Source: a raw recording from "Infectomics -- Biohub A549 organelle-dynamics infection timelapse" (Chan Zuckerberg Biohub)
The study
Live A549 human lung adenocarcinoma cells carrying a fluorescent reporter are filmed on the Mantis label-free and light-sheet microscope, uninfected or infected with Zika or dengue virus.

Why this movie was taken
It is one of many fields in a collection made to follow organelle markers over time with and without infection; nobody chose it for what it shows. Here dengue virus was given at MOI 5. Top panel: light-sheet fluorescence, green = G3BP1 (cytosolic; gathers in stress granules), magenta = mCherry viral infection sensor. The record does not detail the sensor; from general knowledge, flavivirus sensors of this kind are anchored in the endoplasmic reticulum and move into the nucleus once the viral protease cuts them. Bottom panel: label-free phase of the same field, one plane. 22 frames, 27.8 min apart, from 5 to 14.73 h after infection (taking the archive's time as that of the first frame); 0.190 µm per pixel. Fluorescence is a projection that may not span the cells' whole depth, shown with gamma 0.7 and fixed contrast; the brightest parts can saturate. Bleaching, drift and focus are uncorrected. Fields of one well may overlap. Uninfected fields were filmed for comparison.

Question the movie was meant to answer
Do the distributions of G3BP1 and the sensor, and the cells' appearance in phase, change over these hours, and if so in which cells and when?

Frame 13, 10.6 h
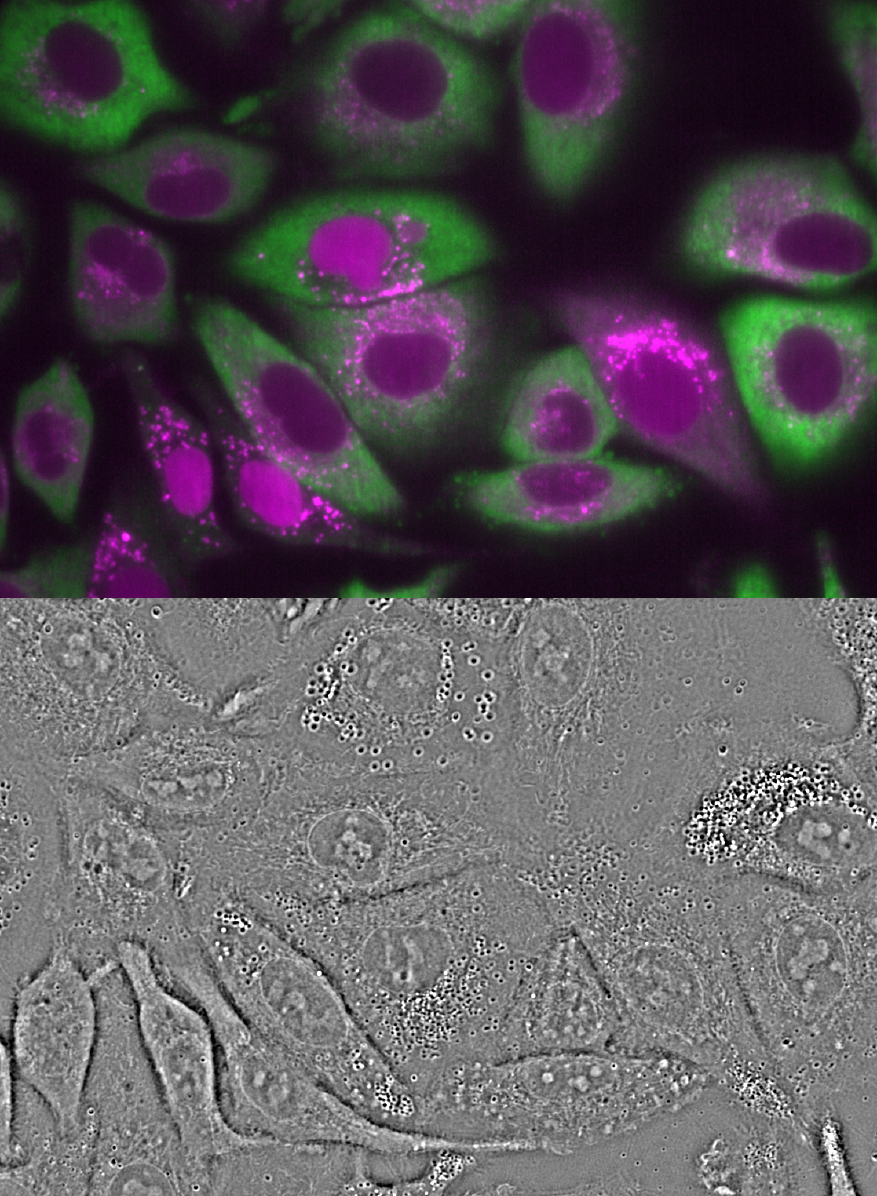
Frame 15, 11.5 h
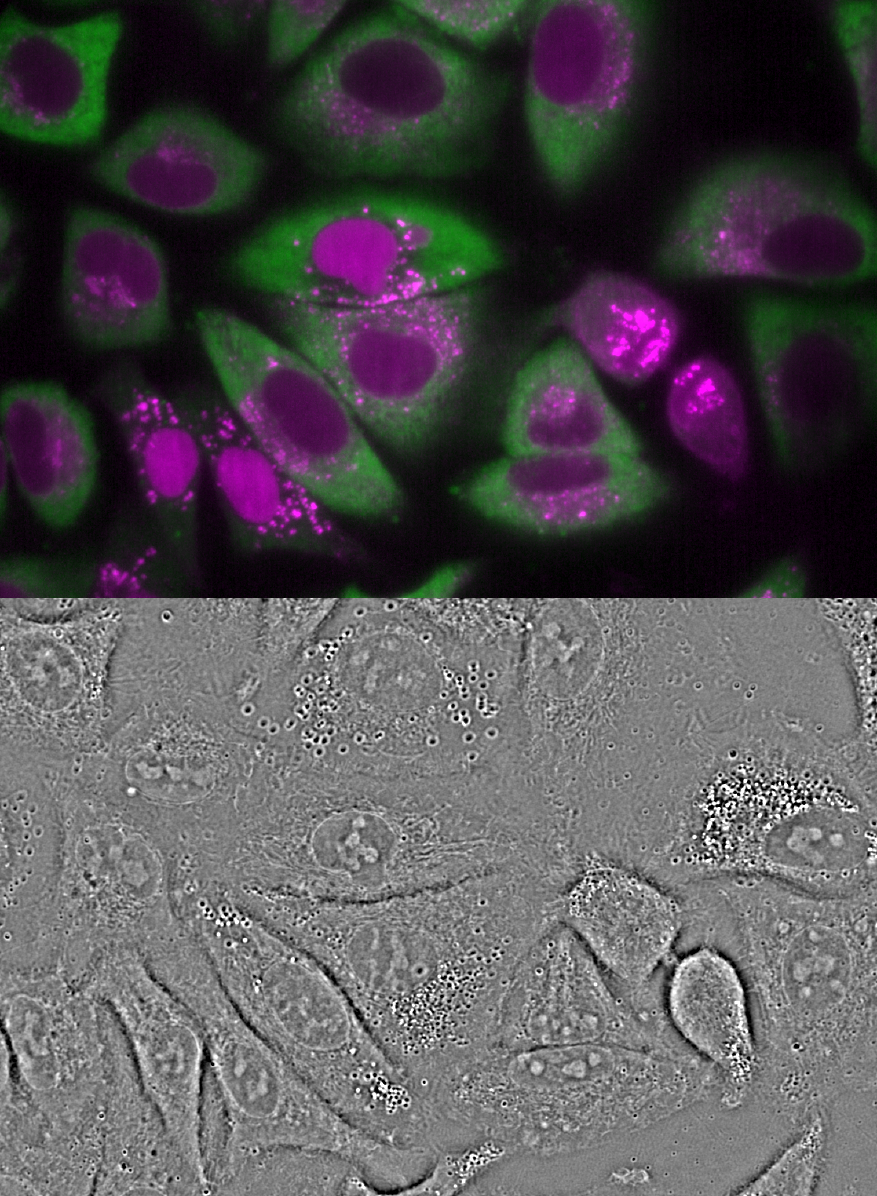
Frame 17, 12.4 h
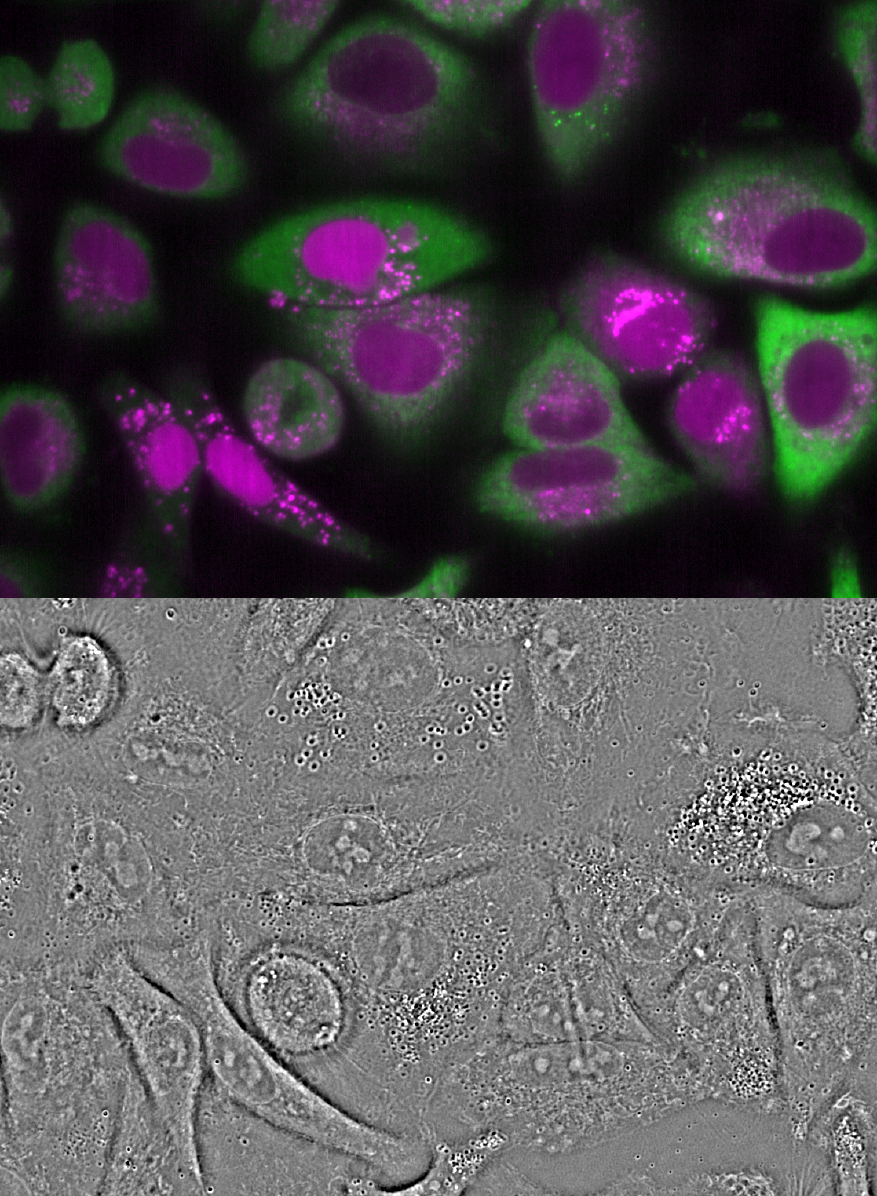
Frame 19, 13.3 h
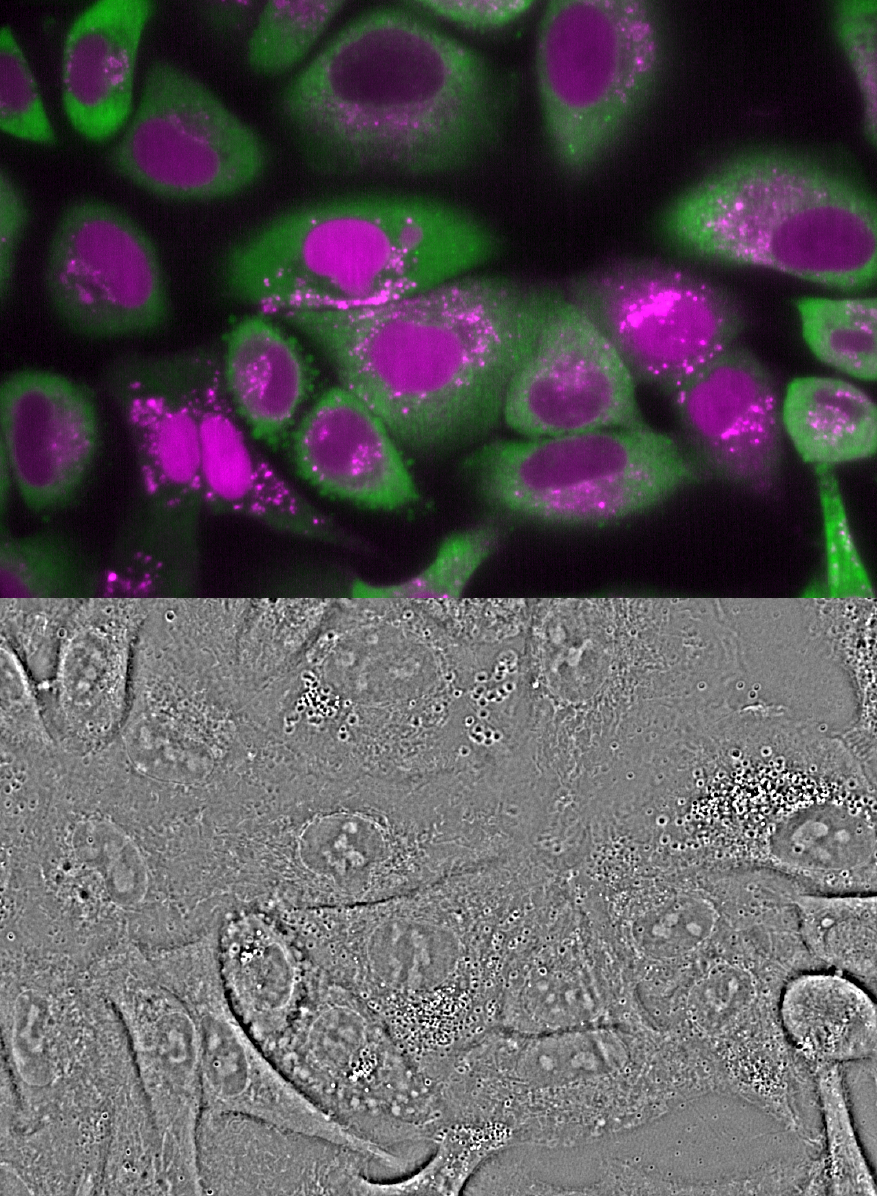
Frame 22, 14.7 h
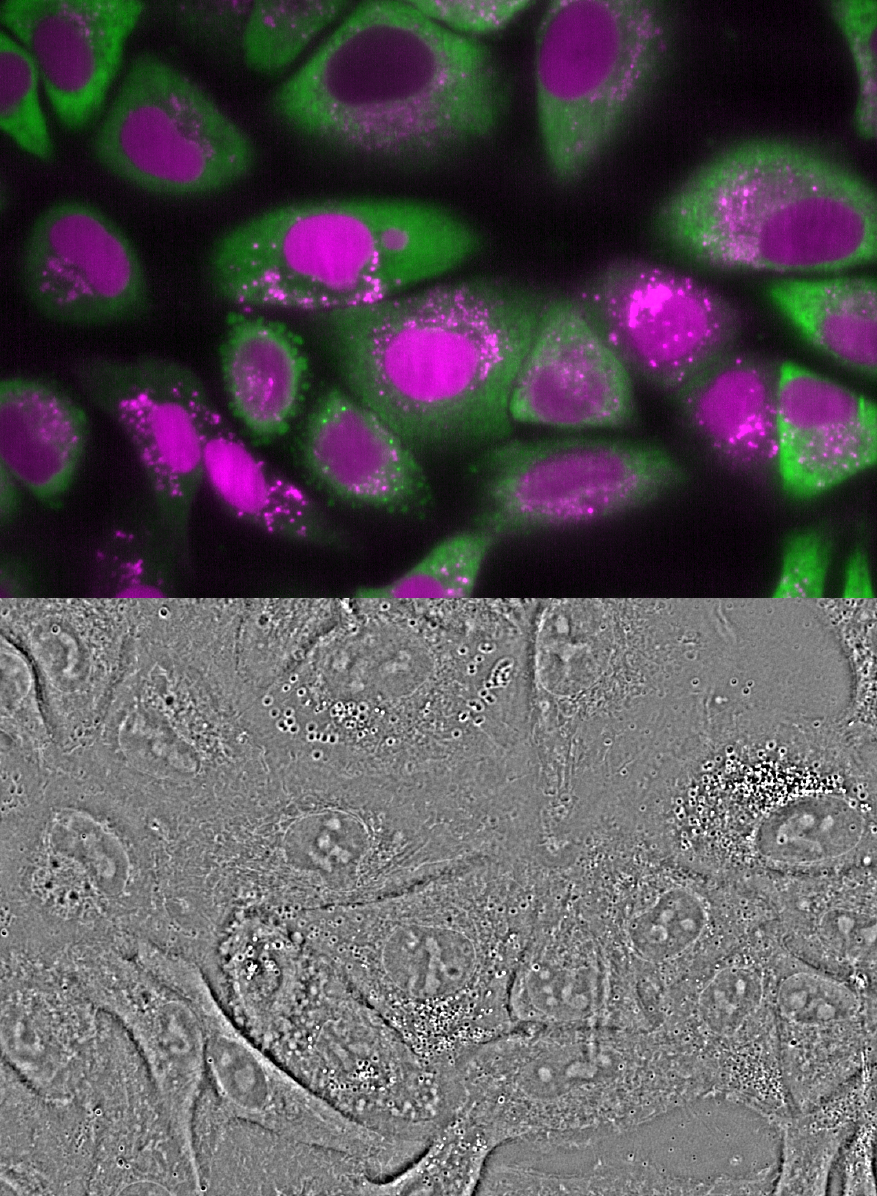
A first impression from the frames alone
G3BP1 granules assemble and vanish within one to two hours in a few cells, regardless of sensor level. Dots separate from the sensor puncta appear at 11.9 h in two cells and are mostly lost by 13.3 h. A new set forms at 14.3-14.7 h in one spindle-cell daughter, while her sister and the most sensor-filled cells stay diffuse. Reversible assembly fits stress granules from brief translation arrest, and argues against a complete flavivirus block on assembly. The difference between sisters suggests a stochastic or locally triggered response.

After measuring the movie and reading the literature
Brief G3BP1 dots in few dengue-exposed cells
In three films of dengue-exposed cells, 6 of about 67 cells suddenly gained small dots of the stress-granule protein G3BP1, which were gone again within about two hours in 3 of the 6, while none of about 50 cells in three uninfected films was seen to do so.

What cannot be tested here comes first: no second marker identifies the dots as stress granules, and nothing in the film reports translation, PKR or RNase L.

What is seen is G3BP1 leaving its smooth distribution in a few cells. In the main movie this happens in 3 of about 19 cells. The upper cell goes from 0 dots to 10 at 11.9 h and back to 0 by 13.8 h; the lens cell follows the same course faintly; one daughter of the spindle cell gains bright interior dots at 14.3 h and keeps them to the end. The dots carry no excess sensor signal and are about 0.6 µm wide. Sharpness does not step when they come or go in the upper and lens cells, and the background change at frames 13-14 is shared with uninfected films.

Two other dengue films show 2 of about 33 and 1 of about 15 cells doing this. Together 6 of about 67 cells gain dots; 3 of 6 lose them completely, 2 fade in part, 1 does not clearly fade. None of about 50 uninfected cells was seen to do so. By field that is 3 of 3 against 0 of 3, which is suggestive and no more. I was not blind, and the detector also fires on surface blebs and on one ambiguous low-sensor cell in its last frame.

The first reader's 'regardless of sensor level' is undecided. All 5 clear granule cells in the sensor-bearing well have a raised or rising nuclear sensor, but almost every cell of the main field does by then, so the association is weak. Level within lit cells is not decisive: the centre cell is brightest without granules, and one pair of sisters has equal sensor and different granules. One pair cannot show a stochastic trigger.

Transient stress granules are the best reading, about 60%. RNase L-dependent bodies, small G3BP1 foci known in A549, remain a serious rival because half the episodes were not seen to end. A low spontaneous rate is not excluded. That a few sensor-lit cells form foci is compatible with strong suppression in the rest; it argues only against an absolute block. Oscillation is not shown, as no cell had a second round.

The record has no paper. Roth and colleagues recall 'few sporadically oscillating SGs' with dengue in Huh7, though they detected none by eIF3B staining. This is a small live example of that kind in A549, with a sensor in the same cells.

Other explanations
1. RNase L-dependent bodies, about 22%. For: small punctate G3BP1 foci in A549 after dsRNA (PMC7008361). Against: complete loss in 3 of 6. But 3 of 6 were not seen to vanish, and the passages read do not give a lifetime in dengue.
2. Spontaneous or imaging-induced granules unrelated to virus, about 13%. For: 0 of about 50 controls cannot exclude a rate of a few percent; field-level p is 0.05-0.10; C2 cells carry no sensor, so that cell's infection is unknown. Against: same illumination and black-level step in controls.
3. Focus, projection or other artefact, about 5%. The archive projection may not span the cell, so dots could leave the imaged depth. Against: no sharpness step in upper or lens; in the C2 cell sharpness is the same across loss (f18 0.148, f19 0.147) but falls later, to 0.118 at f22, so its later smoothness is less secure. Neighbours in the same frames do not gain or lose dots. There is no averaging or splicing of cells, and display gamma was inverted before measuring; 8-bit video compression could alter the faint lens dots but not the >80% dots.
4. Surface blebs: explain several other detector hits and the daughter's baseline, not interior dots.

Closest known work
Nearest opened: PMC5225315 (Roth 2017, passages). It states that the authors had earlier found dengue in Huh7 'induced few sporadically oscillating SGs' (their reference 56, not opened), while their own eIF3B staining detected none in dengue-infected Huh7. Same: rare, transient granules with dengue. Left as new: A549, 11.5-14.7 h, and a sensor in the same cell; no new principle.
PMC7008361 (Burke 2020, opened, passages): small G3BP1 RNase L bodies in A549 after poly(I:C); the main rival.
PMC8177694 (opened; only reference-list matches; abstract says dengue mRNAs largely escape RNase L decay).
Abstracts only: PMC6613768 (Zika disrupts arsenite granules), PMC8857493 (flaviviruses recruit VCP-NPL4 to disassemble granules), PMC10653888 (PKR-dependent eIF2alpha phosphorylation peaks at 24 h in dengue and Zika).

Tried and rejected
- Whole-field dot counts: do not separate conditions; uninfected B4_000001 starts at 94, main at 82.
- Static cluster counts: main 11, C2 16, uninfected at most 8, but C4_000001 false hits 10-14.
- Gain over time: granule cells 11, 9-12; uninfected maximum 6; but in C4_000001 other loci scored 13 (f7), 10 (f22), 9 (f4), 6 (f17). I then looked at them: f7, f4 and main f19 are blebs, f17 small dots at a cell edge, f22 the ambiguous seventh cell. The detector alone is therefore not specific.
- Persistent puncta in the C4_000001 cell near (640,520) are long-lived and not counted.
- C2 cell at >35% keeps 5-11 counts in f19-22 against 1-2 before onset; at >60% 0,0,1,1. So loss of bright dots is clear, return to baseline texture is not.
- Automated nuclear tracking missed many cells, so nuclei (about 19, 33, 15 dengue; 15, 17, 18 uninfected) were counted by eye in single frames and are approximate.
- Not blind. Uninfected B4_002000 and B4_000001 were viewed at 15-16 of 22 frames, B4_001000 at all; the detector ran on all.

